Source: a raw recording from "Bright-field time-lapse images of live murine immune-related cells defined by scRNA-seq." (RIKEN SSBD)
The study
Single live mouse cells were filmed in bright field, then isolated by an automated cell picker and profiled by single-cell RNA sequencing, which gave each cell its type. One set covers three cell lines (T cell, leukemia, hematopoietic progenitor), the other primary blood mononuclear cells (CD4+ T, CD8+ T and B cells).

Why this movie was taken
It is one of many recordings in a collection pairing label-free movies with sequencing-defined cell types; it was not chosen for any event. This cell was typed as the hematopoietic progenitor line; the three lines were imaged as a mixture (inferred from the file name). No treatment or control is recorded; medium, temperature and substrate are unknown. Nikon Ti2-E, 20x objective, one focal plane, 30 frames, 1 min apart, 0 to 29 min. Grey level is optical contrast and depends on focus; there is no reporter. The field is a 32 x 32 µm crop, enlarged 4x to 0.08 µm per pixel, with fixed contrast and no frames dropped or averaged. The crop appears re-centred on the cell in each frame (inferred), so travel cannot be measured.

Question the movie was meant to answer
None is stated for this file. A neutral one: what do the cell's outline, shape and internal texture look like over 29 min, and do they change?

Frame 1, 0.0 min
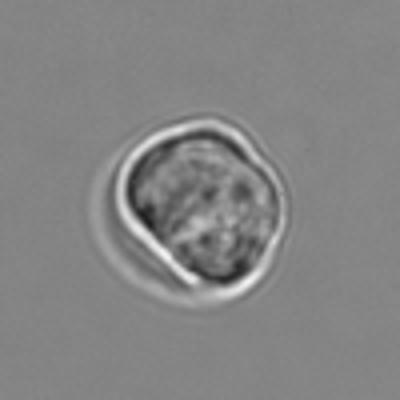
This is a single mouse hematopoietic progenitor-line cell, a type normally grown in suspension. A plasma membrane is tethered to a thin, contractile actomyosin cortex, which encloses a large nucleus and a cytoplasm crowded with organelles. Cortical tension rounds such cells up. Where the membrane detaches or the cortex weakens, internal pressure can push out a bleb, and local actin polymerisation can instead build a lamella or ruffle. The recording tests no treatment; it asks how stable the outline and interior of this sequencing-typed cell are over 29 min.

The cell is intact but already polarised in shape. Its granular body, roughly 13 to 14 µm across, is flattened along one flank, where a smooth, low-contrast crescent up to about 3 µm deep bulges beyond it. The crescent lacks granules, so organelles are excluded from it. That fits a broad bleb filled with clear cytosol, with the sharp line at its base probably marking the old cortex; a thin lamella could look similar, and one frame cannot decide. The opposite side is gently indented, suggesting uneven cortical tension. Dark spots inside could be nucleoli, vesicles or granules; without a label, the nuclear boundary is uncertain. The sharp edge and textured interior give no obvious sign of lysis.

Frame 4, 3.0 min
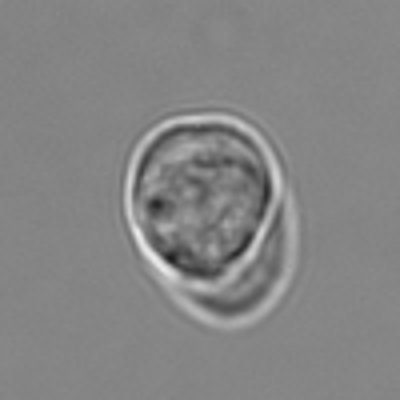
The cell is moving its protrusive activity around its margin rather than holding one fixed front. At 1 min the original crescent is shallower and the flattened flank beneath it has rounded out. By 2 min a thin rim runs round to the neighbouring flank, and by 3 min it has grown there into a lobe about 4 µm deep. The body is now flattened beneath this new lobe, so flattening accompanies the protrusion. The indentation stays roughly in place through the first minute while the crescent shifts, which argues against simple rotation of the whole cell, though some turning is possible.

Probably the cortex reseals and contracts on one side while a bleb or actin-driven lamella spreads on the other. In other rounded cells, such travelling protrusions are called circus movements; one shift cannot establish that here. The lobe contains faint ridges, perhaps membrane folds or rebuilt cortex, which weakens the earlier picture of a bleb of plain clear cytosol. The dark internal spots rearrange too much between frames to follow.

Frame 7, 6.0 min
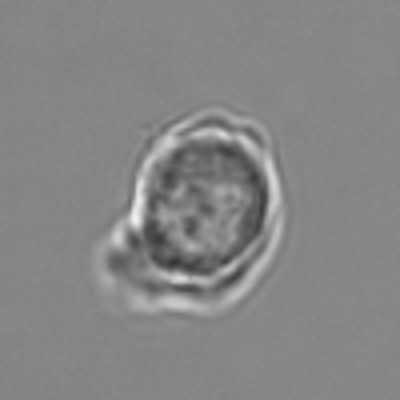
The cell keeps shifting its protrusion around the margin while its cortex contracts strongly on one side. At 4 min one flank pinches sharply inward; by 5 min it is puckered, and by 6 min the pinch is gone, so it was a brief, local contraction rather than a division furrow. Until 4 min the deepest part of the clear margin carries on in the direction it took earlier, but by 5 min it has swung back about a quarter of the way in the other direction, and at 6 min an irregular, dark-spotted lobe about 3 µm deep projects there, beside the formerly puckered flank. This reversal weakens the case for a circus movement running one way round, and a second, shallow cap rising at the opposite end from 5 min shows that protrusion is not confined to one travelling site.

Probably myosin-driven contraction pushes cytosol towards weaker cortex, although actin-driven ruffling would also fit the lobe's ragged edge. The granular core, about 10 by 11 to 12 µm inside its edge, is only slightly more compact than at the start, perhaps because some cytoplasm moved into the rim, though a change in cell height or tilt could contribute. Its inner boundary may mark an organelle-rich core rather than old cortex, as first suggested.

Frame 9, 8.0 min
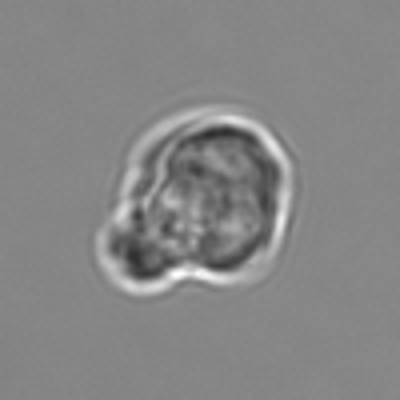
The cell is now moving its organelle-rich interior as well as its margin. At 7 min, clear crescents about 2 to 3 µm deep sit at opposite ends of the cell, while the dark-spotted lobe has narrowed to a knob about 3 µm wide. By 8 min one crescent has disappeared, and the other has shifted along the flank leading to the knob. The granular core now presses against the opposite margin. Two crescents at once weaken the case for a single circus movement; several competing protrusions fit better.

The knob has widened into a lobe about 6 µm across, filled with dark granular material and set off by a fresh cleft on one side. Cortical contraction at the cleft probably squeezes cytoplasm and organelles into it. The lobe keeps roughly its position while the clear margins turn over, so it could be a uropod-like rear, though a cytoplasm-filled bleb is equally possible. The cleft is one-sided and off-centre, which does not suggest cytokinesis.

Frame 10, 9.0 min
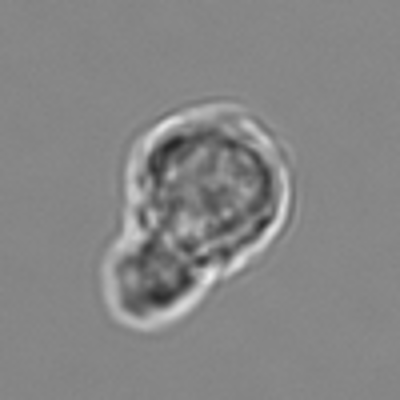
The cell is lengthening by pushing more cytoplasm into the granular lobe, now about 6 µm long, making the whole cell nearly 20 µm from end to end. The earlier cleft has become a broad neck, about 7 µm wide, with inward curves on both flanks. Granular material runs through it, so lobe and body remain continuous. A contractile cortical ring at the neck probably drives cytoplasm outward, giving a hand-mirror shape like that of motile white cells with a uropod. The lobe's persistence favours a uropod over a short-lived bleb, but its fast growth still allows a large bleb. The one-sided cleft no longer counts against cytokinesis, though the unequal halves and wide neck give no positive sign of it.

Meanwhile the clear margin beside the lobe has thinned, and a spotted strip about 2 µm deep has opened on the opposite flank. The lobe stays on much the same side, so simple whole-cell rotation is unlikely. The rounded core, about 10 µm across, stays in the body and may be largely nucleus.

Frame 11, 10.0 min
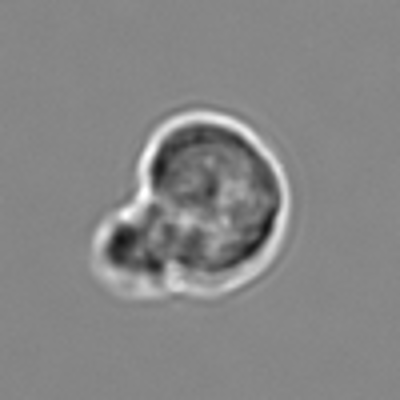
The cell is partly retracting its granular lobe and rounding up its main body. Its overall length falls from nearly 20 to about 17 to 18 µm, and the lobe now lies closer against the body and is swung to one side. The neck is slightly narrower, about 6 µm, with a sharper bend on one flank, but granular material still runs through it. Cortical contraction around the lobe probably returns some cytoplasm to the body. This quick partial reversal fits a large bleb or transient contractile lobe better than steady elongation, although uropods also shorten and swing; progress toward cytokinesis is not seen.

The clear margins along the far end and outer flank have closed, leaving a smooth, taut body edge. A new clear rim about 2 µm deep spans the lobe and adjoining body, bridging a notch in the granular material. Membrane has probably lifted or spread across the old cleft, so protrusive activity is again moving around the margin. A small tilt or focus change could exaggerate the smoother texture.

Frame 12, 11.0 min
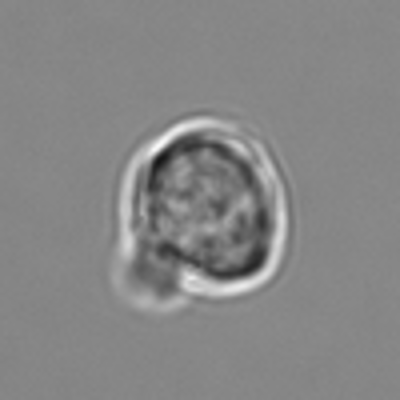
The cell draws its granular lobe in a little further while opening new clear margins around a more compact core. The lobe is now a pale stub projecting about 4 µm, and the whole cell measures about 16 to 17 µm. The stub's outline has become broad and blurred while the body's edge beside it stays sharp, so the lobe has probably moved out of the focal plane, and its paleness is no evidence that its granules have returned to the body. Contraction of the cortex could be shortening it, but a lobe tipped up or down would also look shorter.

On the flank beside the lobe, a granule-poor strip about 2 µm deep has filled the neck's inward bend, and a similar one has opened on the opposite shoulder. Probably membrane lifted off, or actin pushed out, at both sites within a minute, again favouring competing protrusions. The other side of the neck is now a sharp notch, so the rim bridging it at 10 min was short-lived. Erasing one side of the neck argues against a cytokinetic furrow. The lobe's continued position still allows a uropod, though a large bleb tilted out of focus would look the same.

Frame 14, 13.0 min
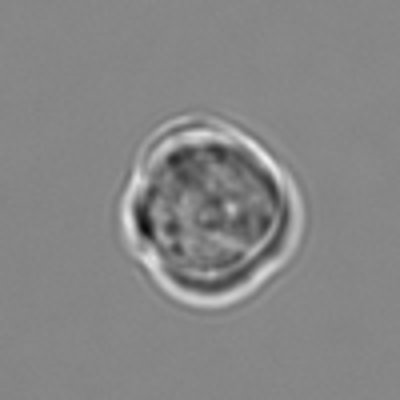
The cell appears to reabsorb its granular lobe and return to a compact, nearly round form while protrusion spreads to other parts of its margin. At 12 min the lobe is a knob about 5 µm across, sharply outlined and still filled with dark material. By 13 min it no longer projects; only a dark patch beside a shallow notch remains on that flank. Cortical contraction probably drew it in within a minute, though it could have swung above or below the body. Its loss weakens both a stable uropod and cytokinesis.

Meanwhile, angular clear folds at 12 min give way to smooth crescents about 2 to 2.5 µm deep, one at the far end and another on the formerly notched flank and neighbouring side. The latter has a sharp inner line, fitting membrane lifted from old cortex, although lamellae or the core's edge could look similar. The core is again round, about 11 µm across.

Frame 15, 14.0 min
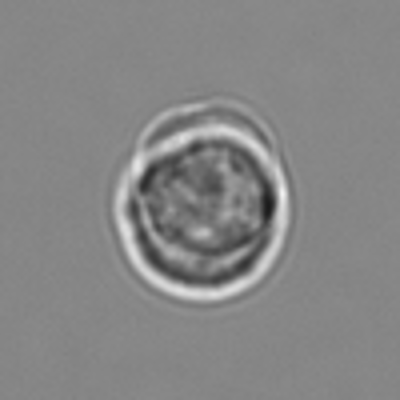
The cell is smoothing over the site of its former lobe and enlarging both end margins around a more compact core. The notch and adjoining dark patch have gone, and that flank now bears a thin part of a crescent that deepens to about 3 µm at the nearby end. The crescent has withdrawn from the other flank, where the core and a new dark patch press against the edge. This redistribution could come from the core shifting or from the whole cell turning.

At the opposite end, a cap about 2 to 2.5 µm deep now spans nearly the body's width. Its faint outer edge overlies a strong body edge, which fits a thin bleb or lamella. The deeper crescent shows the reverse, with a strong outer edge, a faint inner line and some grey material. It is probably thick peripheral cytoplasm beside a displaced, perhaps nuclear, core, which weakens the 13 min reading of membrane lifted from old cortex. No lobe or furrow returns.

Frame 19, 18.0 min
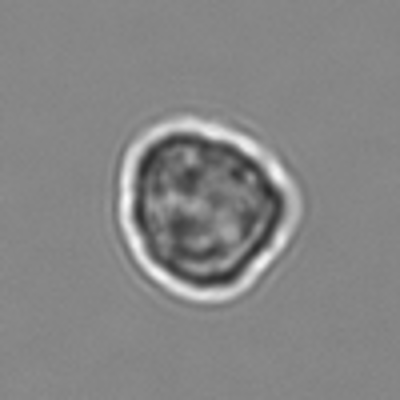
The cell retracts its thin protrusions and spends about three minutes nearly round before losing that symmetry again. The cap has collapsed by 15 min, leaving a faint sliver on the adjoining shoulder that almost disappears by 16 min. Probably actomyosin reassembled beneath the lifted membrane and pulled it back, although withdrawal of an actin-driven lamella would look similar. The opposite crescent thins from about 3 to 1 µm while its outer edge stays smoothly rounded, and the granular interior spreads to fill the cell. This supports the idea of an off-centre core moving back, though tilting could contribute.

The cortex is not fully quiet: a shallow dent at 16 min and a low rim, under 1 µm, at 17 min are both brief. By 18 min two flanks have flattened and meet at a blunt corner with a softer edge. Uneven contraction or a new protrusion could produce this; one frame cannot separate them. The lobe has not returned, making a stable uropod less likely still, and no furrow forms.

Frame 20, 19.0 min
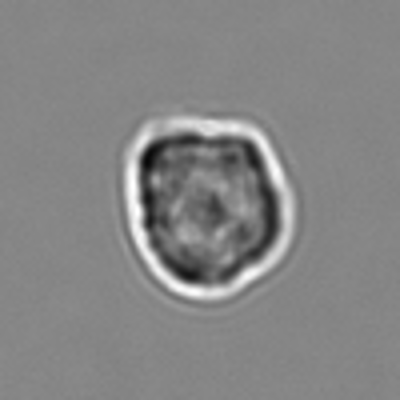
The cell is deforming its cortex at several places at once, with little change in overall size (about 11.5 by 12 µm). The blunt corner seen at 18 min has rounded into a broad bulge, while the end beside one of its flanks has flattened over about 8 µm between two new corners, with a tiny dent midway. The other flank, straight a minute ago, is now shallowly indented. Probably patches of actomyosin contract along the flat and indented stretches, and the displaced cytoplasm rounds out the corner. The smooth opposite side keeps nearly the same outline, so turning of the whole cell is a weaker explanation, though tilting remains possible.

The corner's rounding without a lobe or clear cap weakens the idea that a protrusion was starting there. A softer edge at one new corner could be a thin bleb or ruffle beginning, or simply defocus. The thin crescent inside the margin has also gone, so the interior now reaches the edge nearly all round.

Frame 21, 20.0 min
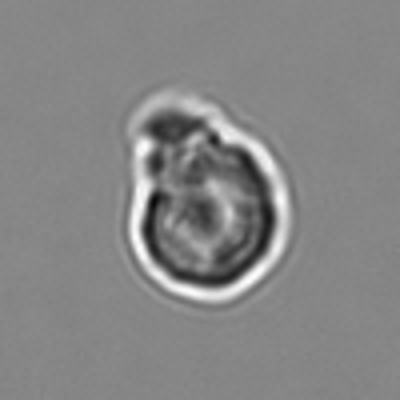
The cell is pushing out a new lobe at the corner whose edge had softened at 19 min, so that softness was probably the start of a protrusion rather than mere defocus. Within a minute the lobe projects about 3 µm across a base of about 6 to 7 µm, lengthening the cell by about 2 µm as its body narrows slightly. The pattern inside the body has turned by about 30° in the same minute, and the corner has moved round with it, so the whole cell has probably rotated while the lobe grew. The indentation on the far flank has smoothed out, and the body is rounder. Probably the cortex gave way at this corner and contraction elsewhere drove cytoplasm out through it, relieving the earlier uneven strain.

The body's strong edge is interrupted beneath the lobe, and grey, spotted material continues into it, which favours a cytoplasm-filled bleb over a thin lamella. The lobe's dark content and blurred rim could also mean that it rises out of focus, so actin-driven ruffling remains possible. Small clefts at its base hint at local contraction, but the broad connection shows no division furrow.

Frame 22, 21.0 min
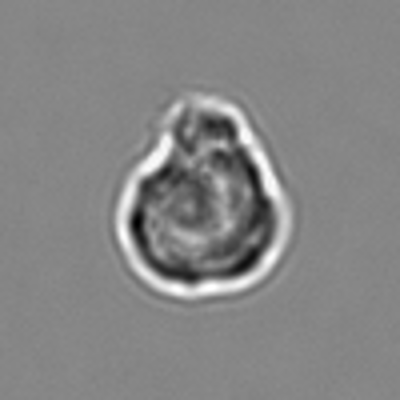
The cell keeps its lobe but reshapes it into a narrower, better-defined neck, rather than extending it further. Total length drops by about 1 µm, while the lobe's base tightens to about 5 to 5.5 µm and the body broadens by nearly 1 µm. Probably outflow has stalled and cortical contraction around the neck is returning some cytoplasm to the body, though a change in tilt could also alter these widths.

The lobe now lies nearly in line with the body, about 20° from its earlier direction. The pattern inside the body may have turned the same way by a similar angle, so continued rotation of the whole cell is the simpler explanation for the new direction. One side of the lobe's base has become a smooth inward curve, while the cleft on the other has filled into an almost straight flank; uneven contraction of the neck could produce that difference. The lobe's edge is sharper on the straighter side, and spotted material still runs through its base, further favouring a cytoplasm-filled bleb in which cortex is rebuilding. A tiny new dent at the opposite end suggests local contraction there too, but nothing indicates division.

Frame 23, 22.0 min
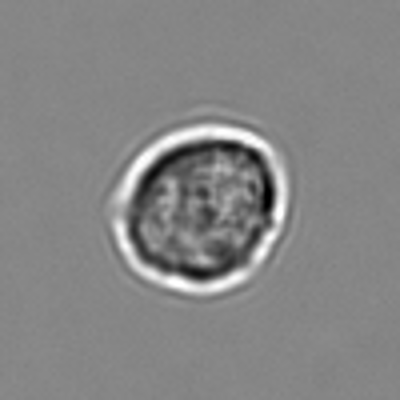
The cell takes in its lobe and rounds up again within a minute, shortening by about another 1 µm. A smooth, continuous edge now closes over the lobe's former end, with no neck or cleft remaining. Probably actomyosin rebuilt beneath the bulging membrane and pulled the cytoplasm back; in other cells a cortex that reassembles inside a bleb can contract and drive its retraction [PMC3989058]. The lobe stood out in only two frames, so it lasted between 1 and 3 min, which argues further against a stable uropod or division.

The body has not widened to accommodate the returned material, so the cell has probably become thicker, or the lobe has swung above or below it. The arc around the core has also given way to more evenly scattered granules that cannot be matched to the previous pattern, which fits either internal mixing or turning.

The cortex is still uneven: the dent opposite the lobe is now a blunt bulge between flattened stretches, and a small notch marks one flank. Across the cell, a tiny soft-edged point interrupts the rim, possibly a new bleb, a membrane fold or local defocus.

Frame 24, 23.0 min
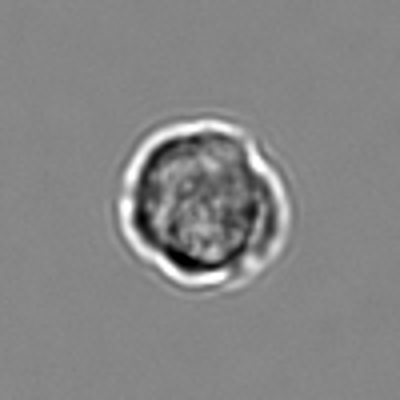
The cell has opened a new protrusion along the flank that carried the small notch at 22 min. Within a minute a granule-poor crescent up to about 2 µm deep and 8 µm long spreads there, bounded at one end by a sharp inward kink. Probably the membrane detached from weakened cortex and cytosol flowed beneath it. A distinct inner line follows the edge of the granular core and could be the old cortex, although a lamella or a shifted core could give a similar double contour. At the other end, the strong body edge stops abruptly and a fainter outer edge overlaps it, suggesting a thinner layer still spreading over the body.

The soft-edged point on the opposite flank has not grown and is nearly gone, so it was not the start of a sizeable bleb. The blunt bulge persists, with a shallow dent now beside it. The core is about 10 µm across and rounder, which fits cortical contraction but could also reflect tilting.

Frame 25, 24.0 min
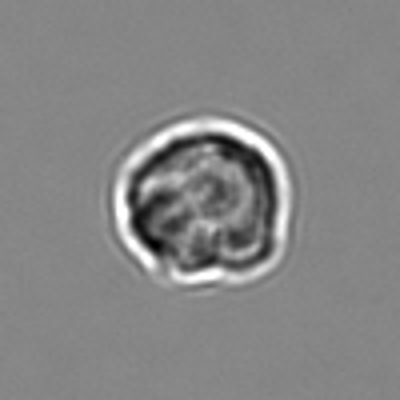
The cell is absorbing its new crescent into a broader, rounder margin while the opposite end flattens. The sharp kink at the crescent's far end has smoothed within a minute, and the strip between the inner line and the outer edge has thinned from about 2 to 1 µm. Probably cortex has rebuilt under the lifted membrane and the granular core has moved outward to meet it. The line's persistence is equally compatible with old cortex or the core's own edge.

At the crescent's other end, the faint overlapping edge has become a stronger, continuous outline, so that layer probably thickened or filled with cytoplasm. A shallow notch now sits near the old junction, and the blunt bulge beyond it has flattened. A new gap with a faint outer edge has opened about 5 µm further round, possibly the next thin bleb or ruffle, although turning could shift such features too. The once-round core has given way to coarse patches and bands, through mixing, tilting or a focus change.

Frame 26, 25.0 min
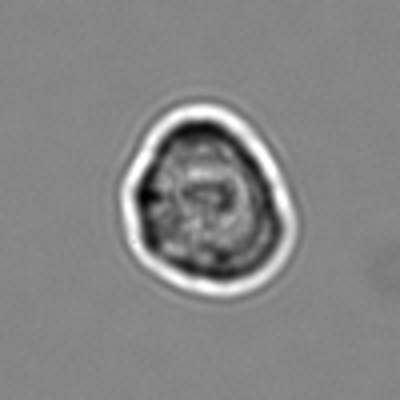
The cell closes its recent membrane irregularities and tapers into an egg shape, lengthening by about 1 µm to nearly 14 µm while its greatest width stays between 11 and 12 µm. The flanks beside the narrow end, opposite the former notch, have straightened, one with a slight inward curve. Probably cortical contraction along them pushes cytoplasm into that end. It has no neck, clear cap or break in the edge, which suggests whole-body deformation rather than membrane detachment, although tilting of a flattened cell could also lengthen the outline.

The gap and shallow notch have gone within a minute, leaving a continuous edge, so the gap did not lead to a sizeable bleb here. The line inside the former crescent persists as a smooth arc about 1 to 1.5 µm from the margin; old cortex and the core's edge both remain possible. A dark spot now sits at a blunt corner on one flank, perhaps an organelle cluster or a membrane fold. The interior is more even, with a central dark arc that cannot be identified without a label.

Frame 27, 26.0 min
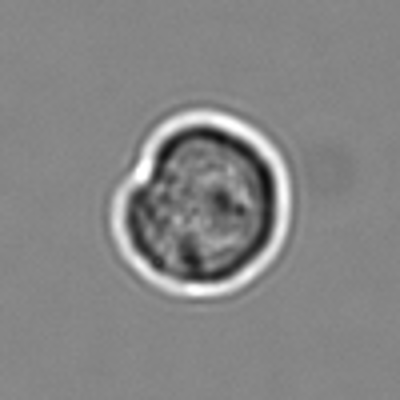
The cell turns the slight inward curve on one flank of its narrow end into a sharp cleft, about 1 µm deep, and rounds out most of its remaining outline. Contraction of the cortex probably concentrated there, while the straight flank across the cell relaxed into a smooth curve. The egg-shaped taper has largely gone, so it was a brief deformation rather than the start of lasting polarity.

Just beyond the cleft, the blunt corner has swelled about 1 µm outward into a broad, shallow bulge. Its weaker edge and granular content suggest cytoplasm pushing out beneath thinner or less tense cortex, although a tilted surface could look similar. The cleft is one-sided, giving no positive sign of cytokinesis.

The dark spot at the corner has dispersed or left focus. The arc inside the former crescent has mostly faded, so it was not a lasting structure or has moved out of focus. A smoother region opposite the bulge contains two dark spots, possibly nucleoli, but the nucleus cannot be identified without a label.

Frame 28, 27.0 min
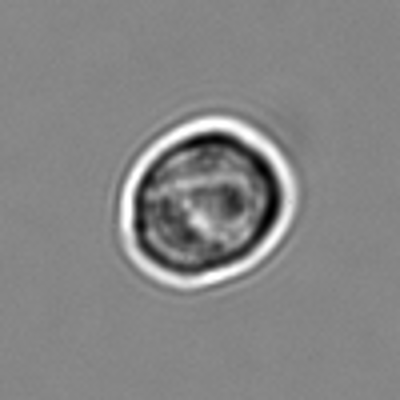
The cell closes its cleft and takes in the adjoining bulge within a minute, returning to a compact, blunt-cornered shape about 11 to 12 µm across. The cleft's flank is now an almost straight, continuous edge, so the local contraction was brief and gives no support to cytokinesis. Probably actomyosin tension relaxed at the cleft while cortex strengthened under the bulge, whose weak edge has sharpened. The cell could also have turned or thickened, hiding some of the bulge.

Tension still looks uneven: a short flattened stretch with a dark spot at its edge remains near the former bulge, and shallow inward curves have appeared on two other flanks. None carries a clear cap.

The fine granules have given way to pale bands separating broader dark patches. Organelle movement, a folded nucleus or a shift in focal depth could produce this. One dark patch lies close to where the two spots were, so a nucleolus remains possible but unproven.

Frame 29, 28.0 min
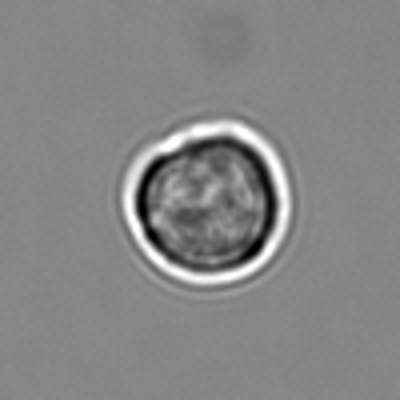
The cell rounds up over most of its margin, to about 11 µm across, while one flank contracts or buckles again. The two shallow inward curves seen at 27 min have smoothed into continuous arcs, so cortical tension has probably evened out there. The long flank that was almost straight, probably the one that carried the 26 min cleft, now has a slight dent about 5 µm long and well under 1 µm deep, with an uneven edge. Renewed actomyosin contraction could draw it in; membrane wrinkling as the cell rounds would look similar. No clear cap or lobe accompanies it, so protrusion is currently quiet.

The broad pale bands and dark patches have broken into finer mottling within a minute. That speed fits organelle mixing, turning or a focal shift, and makes a fixed nuclear fold less likely. The dark patch suggested as a nucleolus can no longer be followed, so that identification gains no support.

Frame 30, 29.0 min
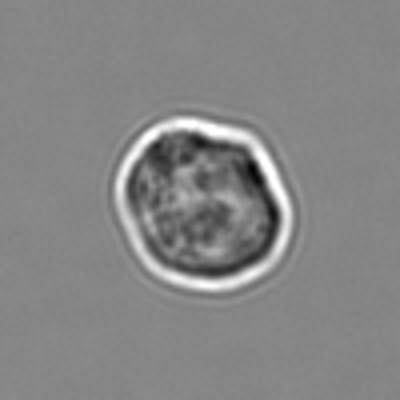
The cell ends the recording by losing its brief roundness again. The dented flank at 28 min now swells outward by about 1 µm into a broad, blunt bulge with dark granules gathered beneath a weaker inner edge. Probably the contracted cortex there relaxed and cytoplasm pushed into it. Beside the bulge lies a new shallow dent, and beyond a corner the next flank has flattened over about 5 µm, so contraction has probably shifted to these sites. A modest turn of the cell could instead have carried the old dent round, but would not by itself explain the new flat flank. The cell is now about 11.5 by 12.5 µm, with no clear cap or neck. The coarser dark clusters inside could reflect organelle movement or focus.

Over 29 min, the outline kept remodelling, with most protrusions and clefts lasting only minutes. The cell did not divide or visibly lyse, and showed no lasting front. Bleb-like cycles of cortical weakening and contraction fit best, but without an actin or myosin label that remains an inference.

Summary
This hematopoietic progenitor-line cell behaves like a pressurised body inside a thin cortex that probably weakens and contracts locally, pushing out protrusions and then recovering them. From 0 to 4 min a granule-poor crescent shifted one way around the margin; at 5 min it swung back, while one flank briefly pinched. From 6 to 9 min, a lobe grew from a ragged projection, filled with granular material and stretched the cell to nearly 20 µm. It then shortened and stopped projecting by 13 min, probably reabsorbed, although it may have swung out of view. The end caps at 13 to 14 min then shrank, leaving the cell nearly round at 15 to 17 min. Corners and dents returned at 18 to 19 min, a second lobe stood out at 20 and 21 min as the cell turned, and a new crescent opened at 23 min. Smaller bulges and clefts followed until 29 min. Bleb cycles fit best, but actin-driven lamellae or ruffles could contribute. The cell did not divide, visibly lyse or keep a lasting front.

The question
The movie answers the descriptive question clearly for the outline and partly for the interior. The outline changed almost every minute: a crescent beside the body at 0 min, a necked lobe at 10 min, flat flanks and corners at 19 min, a gap and notch at 24 min, and a compact cell with a blunt bulge at 29 min. The nearly round interval at 15 to 17 min shows that activity also slowed. Interior texture changed between granular, banded and patchy. Its pattern could be followed convincingly only from 19 to 20 min, when it turned by about 30°, probably continuing to 21 min; elsewhere a minute between frames is too long to separate organelle movement from turning or focus shift. Neither the nucleus nor the mechanism is resolved, and one cell cannot show what is typical of its type.

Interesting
1. The large protrusions came mostly before 15 min; later ones were generally smaller, despite the lobe at 20 and 21 min. The cell may have been settling after handling, or this may be chance. Three other progenitor cells in the collection share no such pattern: one stayed round, one stayed elongated and one kept deforming. Confidence in the trend is moderate; in its cause, low. Longer recordings starting at known times after plating would test it.

2. Some protrusions excluded granules (0, 23 min), while the lobes at 8 to 12 and 20 to 21 min contained them. Perhaps membrane detaching from the cortex admits mainly cytosol, while wider cortical failure admits organelles. Confidence is moderate that the contents differed, low on the mechanism. Membrane, F-actin and mitochondrial labels in fast 3D imaging would help, with blebbistatin and Arp2/3 inhibition to separate contraction from actin-driven protrusion.

3. The visible outline shrank modestly: its area averaged roughly 12 to 14% less from 16 min on than before 15 min, much of the drop coming at 14 to 16 min as the end caps closed. The contrast of the cell's edge meanwhile about doubled over the recording. The cell may have drawn in spread margin and become rounder and thicker, or lost volume; a slow focus drift could also raise the contrast. Confidence is moderate for the smaller outline, low for the cause. Confocal volume measurement would distinguish these.

